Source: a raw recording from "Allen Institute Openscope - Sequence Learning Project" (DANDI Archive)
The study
Head-fixed mice on a running wheel passively watch 2 s natural movie clips (A, B, C) while two-photon microscopy images four visual cortical areas at two depths each. It asks whether cortical neurons come to predict a learned sequence, and whether this is common to several areas.

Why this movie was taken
One of many recordings, not chosen for what it shows. Awake female mouse 688426 (Cux2-CreERT2;Camk2a-tTA;Ai93), posteromedial visual cortex (PM), 275 µm deep, 61 min into a training session, in the random-order block after 500 A-B-C repeats. GCaMP6f in upper-layer excitatory neurons brightens when a cell fires. Left: fluorescence. Right: same field as dF/F against each pixel's median in this clip, 0% black to +34% white, so steady brightness does not show; flickering speckle is noise. 1.21 µm per pixel; 142 frames, about 0.42 s apart, each averaging 4 raw frames; smoothed, motion-corrected. Onsets (s): B -1.2, B 0.8, C 2.8, C 4.8, B 6.8, C 8.8, grey 10.8, B 12.8, A 14.8, A 16.8, B 18.8, C 20.8, A 22.8, grey 24.8-30.8, C 30.8, C 32.8, grey 34.8, B 36.8, C 38.8, B 40.8, grey 42.8, A 44.8, B 46.8, B 48.8, C 50.8, grey 52.8-56.8, B 56.8, C 58.8. Running mainly about 3-9, 15-24 and 45-54 s.

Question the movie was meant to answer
Which cells brighten, when, and does this relate to clips, grey screen or running?

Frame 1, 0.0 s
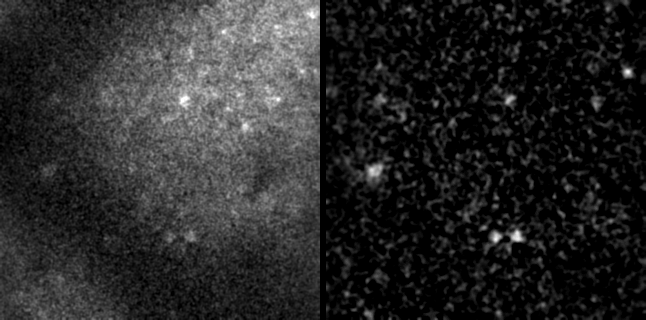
This is a sparse population of upper-layer excitatory neurons in PM, a higher visual area that receives input from primary visual cortex along with feedback and state-related signals. When one of these neurons fires, calcium enters through voltage-gated channels and binds GCaMP6f, which brightens quickly and fades over several hundred milliseconds, so each frame reports roughly the last second of spiking. After 500 A-B-C repeats the clips now come in random order. The recording can show whether cells follow a particular clip, the grey screen or running, but a sign of learned prediction would need many repeats.

At the start the mouse is 1.2 s into clip B and not yet in a main running bout. Only a few neurons are active: an adjacent pair and a larger cell off to one side are clearly above their own medians, as is a compact spot near the field's edge, possibly a small soma or a process. Two others are weakly raised. The pair and the larger cell lie in dim tissue, probably shadowed by an overlying vessel, while some steadily bright cells show no dF/F rise, so resting brightness does not reveal who is firing. Clip B may be driving these cells, but one frame cannot separate that from spontaneous firing.

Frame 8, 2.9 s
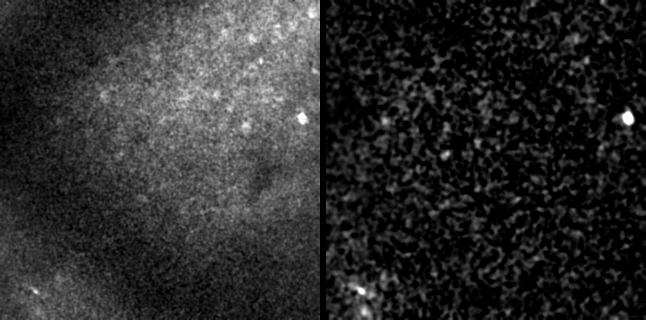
The neurons active at the start fall silent and do not fire again when clip B repeats, so the clip alone does not reliably drive them. The larger cell and edge spot are gone by 0.4 s, while the adjacent pair weakens and one member lingers to 0.8 s. At 2.1 s, nearly the same point in the second B as the opening frame, no cell stands out. In between, only brief single-cell signals appear, including one in the tissue patch beyond the dim band at 1.7 s.

At 2.9 s a different cell near the field's edge is strongly raised, with two weaker sources in that patch. Clip C began only about 0.1 s earlier, which leaves little time for a visual response and GCaMP6f's rise even though each frame averages about 0.4 s, so running onset or spontaneous firing is as plausible. The steady cells vary here no more than their usual noise, so a change of focus is a poor explanation for this cell's rise or for the loss of the opening cells.

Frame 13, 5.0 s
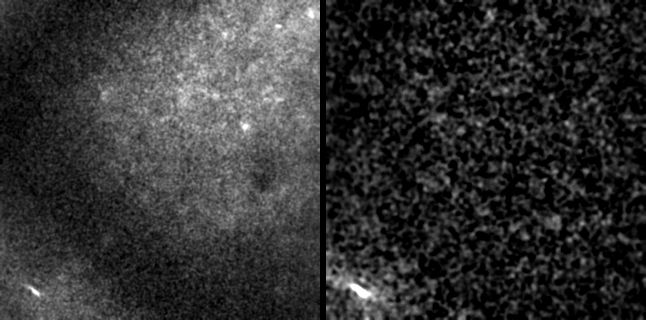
The neuron near the field's edge probably fires a burst early in clip C and then falls silent. It holds a rise of about 60% from 2.9 to 3.8 s, is still near 47% at 4.2 s, drops to about 19% at 4.6 s and is close to baseline by 5.0 s. A held peak and then a fall within a second fit sustained firing followed by calcium clearance and GCaMP6f decay. The neuron was already bright about 0.1 s into the first C but is not driven again about 0.2 s into the second, so it does not answer each C onset alike.

Beyond the dim band, an elongated source peaks at 3.4 s, when thin processes leave both its ends, so it is probably a stretch of dendrite or a narrow soma with its dendrites. It fades to a faint line by 4.2 s, is gone at 4.6 s and returns abruptly at 5.0 s. Both rises fall near C onsets, but the mouse is now moving slowly, and small depth shifts could also move a thin process in and out of focus. A rounder, soma-like source in the main tissue rises only weakly, from 3.4 to 4.2 s.

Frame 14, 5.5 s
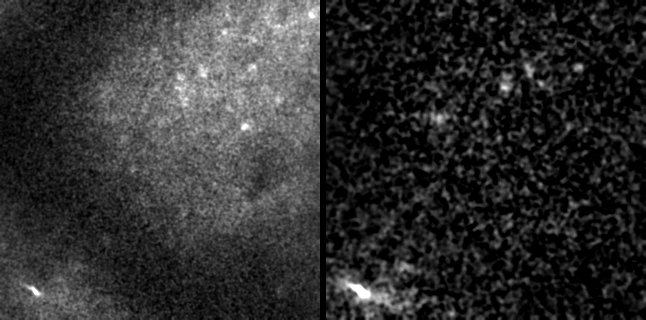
Several cells in the main tissue become weakly raised together about 0.7 s into the second C in a row, while the elongated source beyond the dim band stays strongly raised for a second frame, with a broader faint glow around it. That persistence fits sustained calcium entry, and the glow could come from nearby dendrites and axons, though out-of-focus light from the same bright source would look similar.

The four or five small sources in the main tissue were near background at 5.0 s. A visual response to clip C is possible at this delay. The slow running could also contribute, but in PM other work finds that running raises the activity of some neurons and, on average, lowers it during visual stimuli [PMC8967903], so a shared boost is not expected. No such group was noted at the matching point of the first C, and the steady cells as a set change more in this frame than in any before it. A small depth shift, bringing different cells into focus, is therefore at least as likely as synchronous firing.

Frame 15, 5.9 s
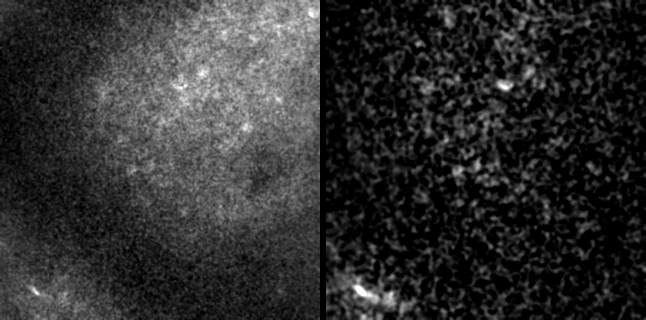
The weakly raised group does not stay active together. About 1.1 s into this second C, one member strengthens into a compact, crescent-like source, so this neuron probably fired again or kept firing. GCaMP6f lies mainly in the cytoplasm, so a crescent could be the rim around a nucleus, although two touching cells would look alike. Its nearest neighbour stays weakly raised, while the other members sink toward background, and a faint new pair appears nearer the dim band.

Beyond that band, the elongated source weakens but remains clear, as expected if firing slows and calcium is cleared, and a second, fainter source beside it now stands out from the glow.

This split argues against a uniform response of the group to clip C or running. Focus still matters: the steadily bright cell near the dark vessel-like patch also turns dimmer and more diffuse during this run, so some of the turnover may be a depth shift.

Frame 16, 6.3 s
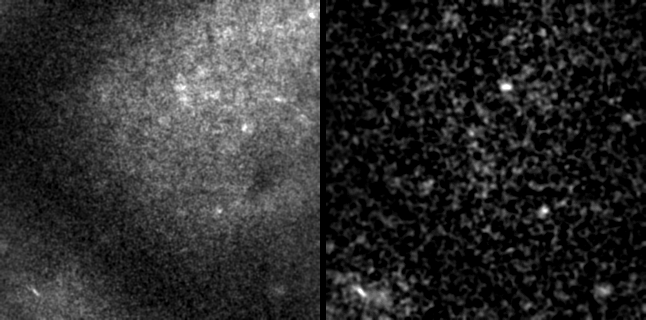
About 1.5 s into the second C, activity stays sparse and keeps changing membership. The crescent-like neuron remains strongly raised in the same place, so it probably kept firing, or its calcium has not yet cleared. Its signal is now a compact spot, which weakens my suggestion of a cytoplasmic rim around a nucleus. Its neighbour and the faint pair fade, while a small source below the vessel-like patch rises abruptly and a broader, soma-like one glows weakly in dim tissue.

Beyond the dim band, the elongated source stays raised but narrows to a thin streak as its companion sinks back into diffuse glow. A lasting signal confined to a thin shape favours a dendrite or other process over a soma.

This turnover within one clip does not look like a shared answer to C or running. A fine, curved process appears in the tissue above the steady cell near the vessel-like patch, but the steady cells as a set stay within their usual noise, so a depth shift is possible rather than shown.

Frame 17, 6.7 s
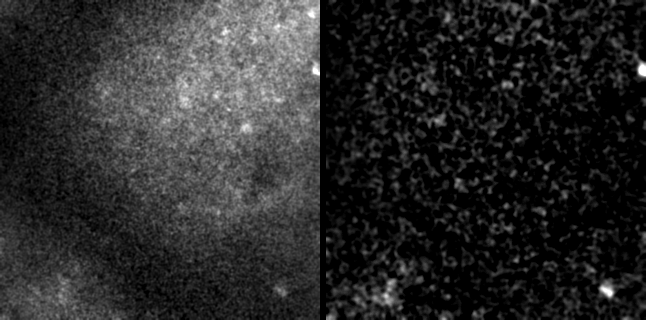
Two neurons take over as the earlier sources drop out, about 1.9 s into the second C. The soma-like cell in the dim tissue, faint at 6.3 s, is now strongly raised in the same place and also stands out in raw fluorescence, so it has probably fired more spikes. A very bright source, probably another soma, appears abruptly at the field's edge, where the frame cuts it off. Clip B is at most just starting, so neither rise is likely to be a response to it; late C content, running or spontaneous firing remain possible.

The crescent-like neuron falls to a weak signal, as expected once firing stops and calcium is cleared. The streak beyond the dim band and the source below the vessel-like patch vanish within one frame. Both were already modest, so burst decay could be nearly that fast. The curved process seen at 6.3 s disappears too, which leaves room for a depth shift, but the steady cells show none beyond their usual noise.

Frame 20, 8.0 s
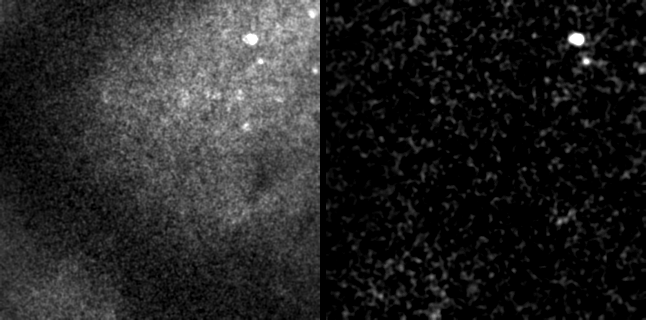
One neuron now fires strongly, most likely in a burst that began about 0.8 s into clip B and continues while the mouse is still running. It was at background at 7.2 s, but by 7.6 s it is one of the brightest cells in raw fluorescence, and it stays so at 8.0 s. A smaller neighbour rises and persists with it, either a second cell or a process of the same neuron. The steady cell near the vessel-like patch stays compact throughout, so a focus shift is a poor explanation for this rise. The delay suits a response to content within clip B, yet the B that began at 0.8 s did not evoke it at this point, and the first B can be seen only from 1.2 s onward; running may raise its gain, or the firing may be spontaneous.

The edge source stays strong across the onset of B until 7.6 s, then drops to a weak spot. That persistence makes a real calcium transient likelier than a focus change. The cell in dim tissue had already faded by 7.2 s, so these neurons do not fire as one ensemble.

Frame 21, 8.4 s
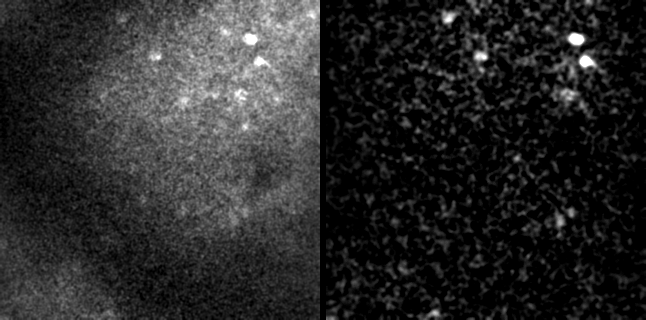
The smaller neighbour now probably fires strongly itself, about 1.6 s into clip B and still during running, while the first neuron stays strongly raised for a third frame. The neighbour climbs from about 27% to 45%, with a short, pointed extension, likely a soma with the base of a dendrite. Because it climbs while the first cell stays level in raw fluorescence, a separate neuron is now likelier than a process of the same one.

Two more compact sources appear away from this pair and a diffuse glow rises over the steadily bright cells below it, while the edge source fades out. Late content in B could recruit several cells, as could running or local recurrent excitation, but one presentation cannot separate these. The steady cell near the vessel-like patch is unchanged, so a depth shift is a poor explanation for the neighbour's gain or for the newcomers.

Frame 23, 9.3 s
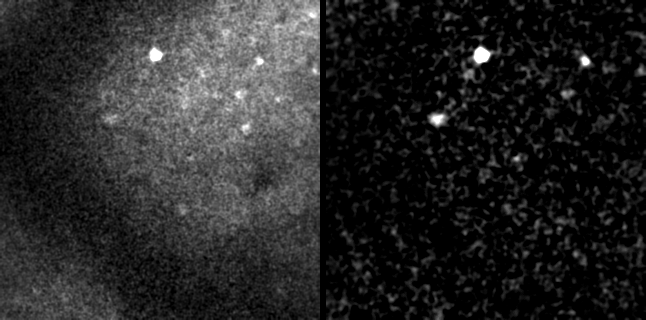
A new neuron takes over with a strong burst as the first neuron falls silent. Already raised at 8.4 s, it becomes intense by 8.8 s, with a thin sideways process that is probably a dendrite, and it is just as strong at 9.3 s. Its rise began before clip C, so C did not start it; late B content, running or spontaneous firing could have. The dendrite fades while the soma stays bright, perhaps because a thin process clears calcium faster, or because it slipped out of focus.

The diffuse glow resolves at 8.8 s into a compact source, likely one soma that fired, and sinks by 9.3 s. A further source nearer the middle of the tissue is clear in that one frame only. The first neuron's smaller neighbour weakens more gradually, supporting separate firing.

By 9.3 s, about 0.5 s into C and near the end of running, a soma-like source appears beside the dim band. That delay suits a visual response, but late B content or spontaneous firing would fit one such rise as well.

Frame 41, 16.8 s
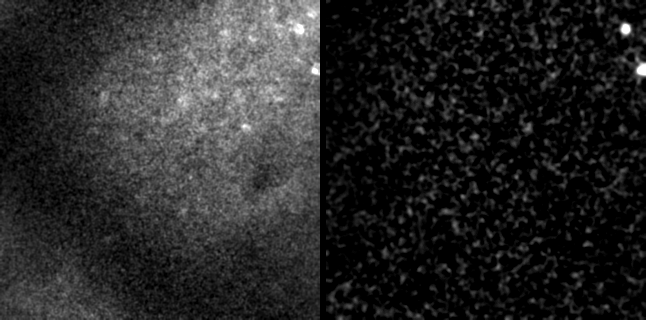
The population falls quiet after running ends and becomes active again in the next bout. By 10.5 s, late in clip C, the strongly bursting neuron has weakened to about half its peak, as expected when firing slows and calcium is cleared, and only one broader source joins it. From 10.9 to 16.4 s, through grey, clip B and the first A, no cell stands out beyond faint, brief rises. The steady cell near the vessel-like patch stays visible, so this is probably real silence rather than lost focus. The pair that fired late in the previous B, during running, is absent at 14.3 s, so B alone does not reliably drive it.

At 15.6 s, with running resumed, there are only faint rises. By 16.8 s two neurons near the field's edge are strongly active; one is the cut-off source from 6.7 s, and the other was faintly raised at 16.4 s. The second A is only starting, so it is unlikely to explain them; late content of the first A, locomotor gain or spontaneous firing could.

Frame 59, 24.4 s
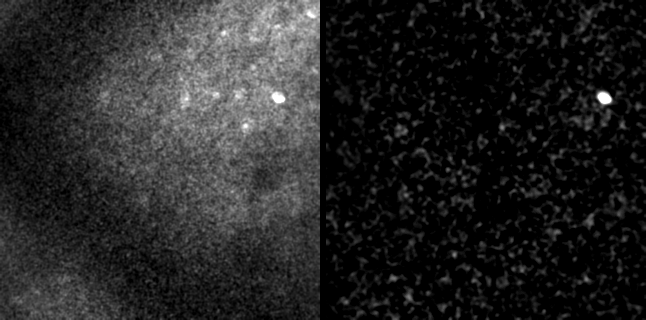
Neurons in PM keep firing a few at a time while the mouse runs, with a quiet gap late in the bout. The cut-off edge neuron is silent by 18.1 s, while the neuron that burst early in C at 2.9 s is active again at 17.7-18.9 s, late in the second A. At 19.4 s, 0.6 s into clip B, three others are moderately raised, one of them the neuron that burst 0.8 s into the previous running B. Around the change from B to C, activity peaks: a neuron in dim tissue, one of the opening pair, starts at 20.6 s while B still plays and reaches about 48% at 21.0 s, when three more sources are raised, and one of these is intense at 21.5 s. The pair neuron also fired in B at 0.0 s, but not clearly in the three Bs between.

The field is almost silent from 21.9 to 23.6 s, despite running and clips C and A, so my earlier picture of running as the active state was too simple.

At 24.0 s, as running ends and about 1.2 s into A, one neuron becomes intensely raised, and it stays so at 24.4 s, probably from a burst. It was already faintly visible at rest, so a focus shift is an unlikely explanation. It was silent throughout the two earlier As, so A alone does not reliably drive it; spontaneous firing is equally possible.

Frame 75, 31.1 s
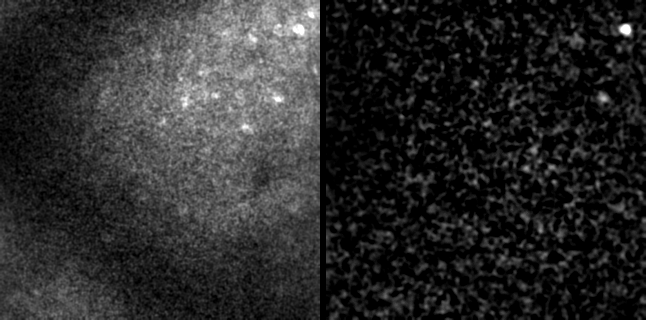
PM neurons keep firing without a movie clip or running. The neuron that was intense late in A stays strongly active about 3 s into grey, far longer than one GCaMP6f decay, so it probably kept spiking. Its signal dips only a little at 26.9 s, too little to prove a separate second burst, and falls near rest at 28.2 s, then creeps up again from 29.9 to 30.7 s, before any clip returns. This persistence weakens the idea that A's content drives it; A may have triggered the start, but spontaneous or recurrent drive is likelier for the rest.

Other cells fire too: a soma-like one in the main tissue jumps to about 55% at 25.7 s, 0.9 s into grey, and fades over 1.3 s. At 26.9 s another is strong with weaker neighbours, one of them a cell raised in C at 5.5 and 21.5 s, so it does not need a clip. A weaker source lasts from 28.2 to 29.0 s. The steady cell near the vessel-like patch stays visible, so large focus loss is unlikely.

At 31.1 s a neuron near the edge, one of the two active at 16.8 s, is intensely raised, 0.3 s into C. A fast visual response is just possible, but firing could have begun before the clip.

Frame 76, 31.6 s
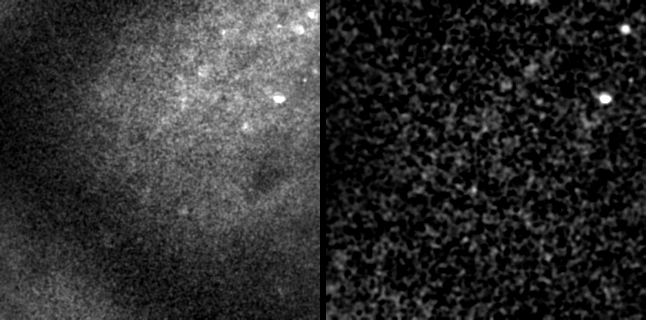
The neuron that was intense late in A and through early grey probably fires another burst, now about 0.8 s into clip C with the mouse not in a running bout. It was raised at about 20% from 30.7 to 31.1 s, and it climbs again to one of the two strongest signals in the field, clearly brighter in raw fluorescence. The delay suits a visual response to C. However, its rise was already under way in grey, it fired for seconds in grey without any clip, and it was silent at the same point of the C that began at 20.8 s. Recurring spontaneous firing, perhaps boosted by C, is therefore at least as likely as selectivity for C.

The edge neuron shrinks to a somewhat smaller signal, as expected if its firing has slowed and calcium is being cleared. The steady cells as a set stay within their usual noise, so a depth shift is a poor explanation for either change.

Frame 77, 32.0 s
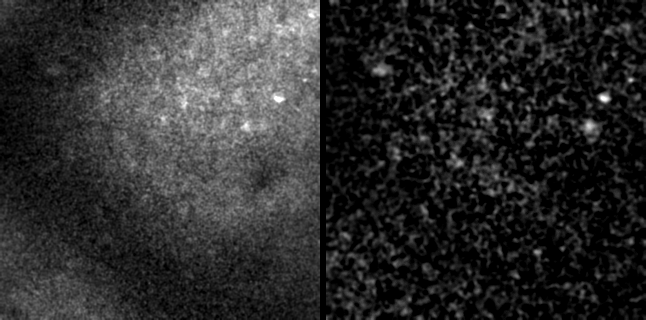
Two more neurons probably start firing about 1.2 s into clip C, with the mouse outside its main running bouts, while the neuron that burst at 31.6 s stays strongly raised. One newcomer is a broad, soma-like source right beside the steady cell near the vessel-like patch; the other is in the dim tissue. Both were weak or at background one frame earlier and are faintly visible in raw fluorescence. The bursting neuron's spot shrinks only slightly, so it may still be firing, though calcium left from its burst could look the same.

The edge neuron almost disappears, so its activity did not last through the clip. The steady cells, including the one near the vessel-like patch, change no more than their usual noise, so falling calcium explains this loss better than a depth shift. C content could recruit the newcomers at this delay, yet the near-silence at the matching point at 21.9 s argues against a reliable population response.

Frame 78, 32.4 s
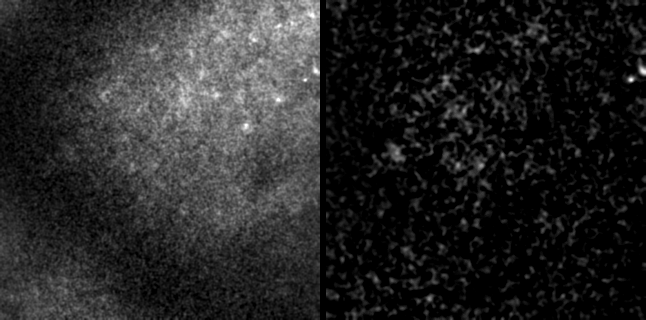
Activity shifts to the field's edge about 1.6 s into clip C, while the three sources raised at 32.0 s drop out together. The source cut off by the edge, the same one that was strong at 6.7 and 16.8 s, rises within one frame to about half its earlier peaks, so this neuron has probably just fired again. The small spot beside it, already in focus and weakly raised at 32.0 s, strengthens too; it could be a second cell or a process of the same neuron.

The neuron that burst at 31.6 s falls almost to its median and is now only a dim resting spot in raw fluorescence, so its firing has probably stopped. The loss is steep but had only a modest signal to clear, and the steady cells do not shift beyond their usual noise, so a depth shift need not be invoked. The newcomers' one-frame signals are consistent with a few spikes each, though so brief a rise is weak evidence. Late C content may drive the edge pair, but spontaneous firing remains possible.

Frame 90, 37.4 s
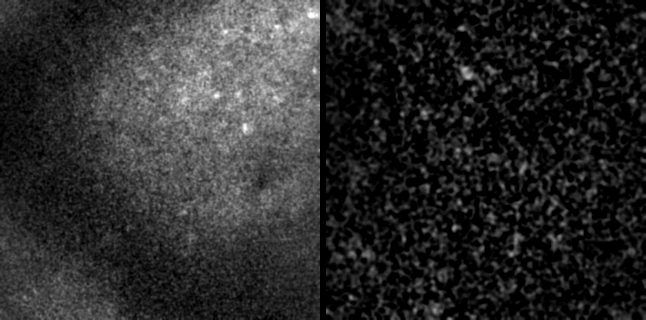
The PM population falls nearly silent through the second C, the grey screen and the start of B, outside the main running bouts. The edge-cut source has lost its strong signal by 33.2 s, while the spot beside it stays raised, then fades over about two seconds. These different time courses favour two neurons over a soma and its process, the spot probably firing a little longer.

The neuron that burst 0.8 s into the first C shows no rise at 33.2 or 34.1 s, 0.4 and 1.3 s into the second, which further weakens selectivity for C. A source beyond the dim band rises moderately at 33.7-34.1 s and again at 36.2 s in grey. The steady cell near the vessel-like patch brightens modestly from 34.5 s, before grey begins, until about 35.8 s, so a low rate of firing is likelier than a response to the screen going blank.

Two different, weak sources appear late in grey and 0.6 s into B. They could be slight firing; neither shows a strong response to B.

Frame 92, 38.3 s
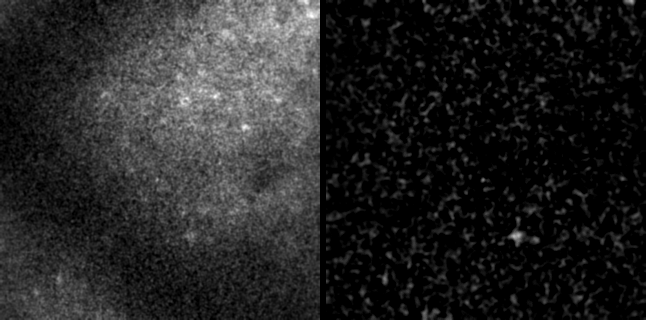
One neuron at the margin of the dim band probably fires a brief burst about 1.1 s into clip B, with the mouse outside its main running bouts. It was barely visible at 37.4 s, becomes a compact, intense, soma-like source by 37.9 s that also stands out in raw fluorescence, and is clearly weaker by 38.3 s, with faint extensions that may be proximal dendrites. This fast rise and slower fall fits calcium entry followed by clearance and GCaMP6f decay.

A weaker source beside the vessel-like patch appears at 37.9 s and is gone one frame later, so it is less secure: a few spikes or noise. By 38.3 s a source cut off by the field's edge begins to rise.

The bursting neuron is one of the opening pair. It was active 1.2 s into B at 0.0 s and began firing about 1.8 s into B at 20.6 s, so it has now fired in the second half of three of the six Bs. A weak preference for late B content is possible. It gave no clear response in the other three, at 2.1 s for example, so any selectivity is unreliable and chance remains a fair explanation.

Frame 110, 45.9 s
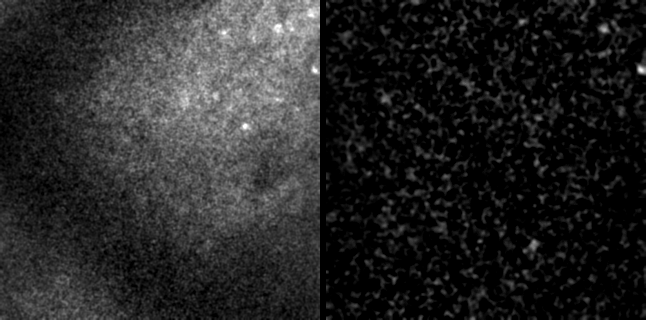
The neuron at the margin of the dim band probably fires a second, larger burst: fading at 38.3 s, it is strong again by 38.7 s, about when B gives way to C, stays so to 39.5 s and is near baseline by 40.0 s. C content is unlikely to have started it, and my "brief burst" within B was only part of a longer episode spanning both clips.

Firing then passes to other cells. A soma-like neuron beside the vessel-like patch is intense at 42.1-42.5 s, about 1.3 s into B, and gone by 43.3 s in grey; it was not raised near the same point of the previous B. The edge-cut neuron, active several times before, is raised at 40.4 s, late in C, and fades as B starts. It fires strongly again at 43.8-44.2 s, in mid-grey and before running, weakens at 44.6 s, is intense at 45.0-45.4 s as A begins, and is fading at 45.9 s. Bursts late in C, in grey and across A's onset suggest recurring spontaneous firing rather than a response to one clip.

Two weaker sources also appear at 45.9 s. The vessel-like patch broadens at 44.6 s, so movement may alter focus around running onset.

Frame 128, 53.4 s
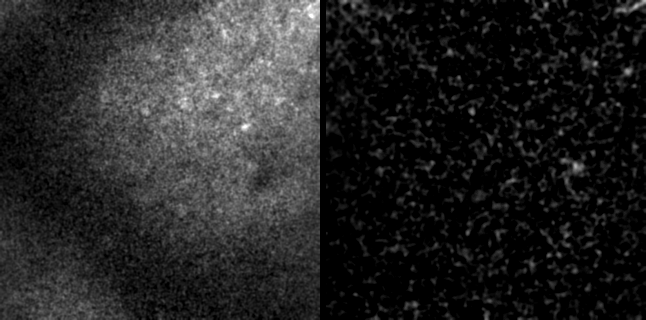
The PM population stays sparse but active through this run, with different neurons firing in turn rather than as one ensemble. The earlier edge-cut source is silent by 46.7 s, when a different edge-cut neuron is already at its peak, about as B starts, so B's content is unlikely to have driven it. It fades over two seconds. By 48.8 s a neighbouring neuron, a soma-like cell in dim tissue and two smaller sources are strong late in that B, and none remains clear at 49.2-49.6 s.

A neuron among the steady cells becomes intense at 50.1 s, 1.3 s into the next B and before C, and stays so to 50.9 s; it was weakly raised at the same point of the opening B, but not in the Bs between. At 51.3 s, 0.5 s into C, two neurons near the edge jump to about 59% and 32%. The weaker is the one that fired 0.3 s into C at 31.1 s, but also at 16.8 s in A; the stronger lies beside, but is separate from, the cell that burst at 2.9 s. At 51.7 s a cell that is probably the opening pair's other member joins. These have nearly gone by 52.2 s, when the steady cell near the vessel-like patch brightens modestly; the small cell that fired at 8.4 s is raised at 52.6-53.0 s.

By 53.4 s, in grey, only modest signals remain, one beside that patch. Streaks at the field's corners suggest slight movement. Running thus accompanies sustained turnover here, without clear clip selectivity.

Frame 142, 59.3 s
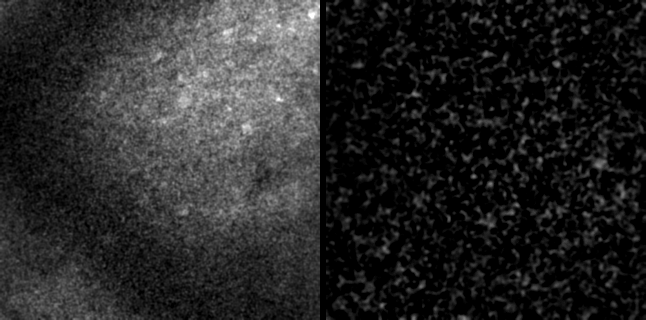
The PM population falls nearly silent as running ends and stays quiet through grey and into the next clips. The source beside the vessel-like patch strengthens briefly at 53.9 s, is only faint at 54.3 s and is gone by 55.5 s, as expected once a few spikes' calcium is cleared. No cell stands out at 55.5 or 56.4 s, although the steady cell near the patch remains visible, so this is probably a real lack of strong firing rather than lost focus.

At 56.8 s, just as B begins, one cell near the field's edge jumps to about 33%. It is already fading at 57.2 s, 0.4 s into B, when a weak source also shows beyond the dim band. A peak so close to the onset is early for a response to B, so firing at the end of grey is likelier. These have largely faded by 58.5 s, and at 59.3 s, 0.5 s into C, only a weak source shows near the patch. Quiet also followed the first run, but the strong bursts in the earlier long grey, without running, show that neither stillness nor grey by itself silences these neurons.

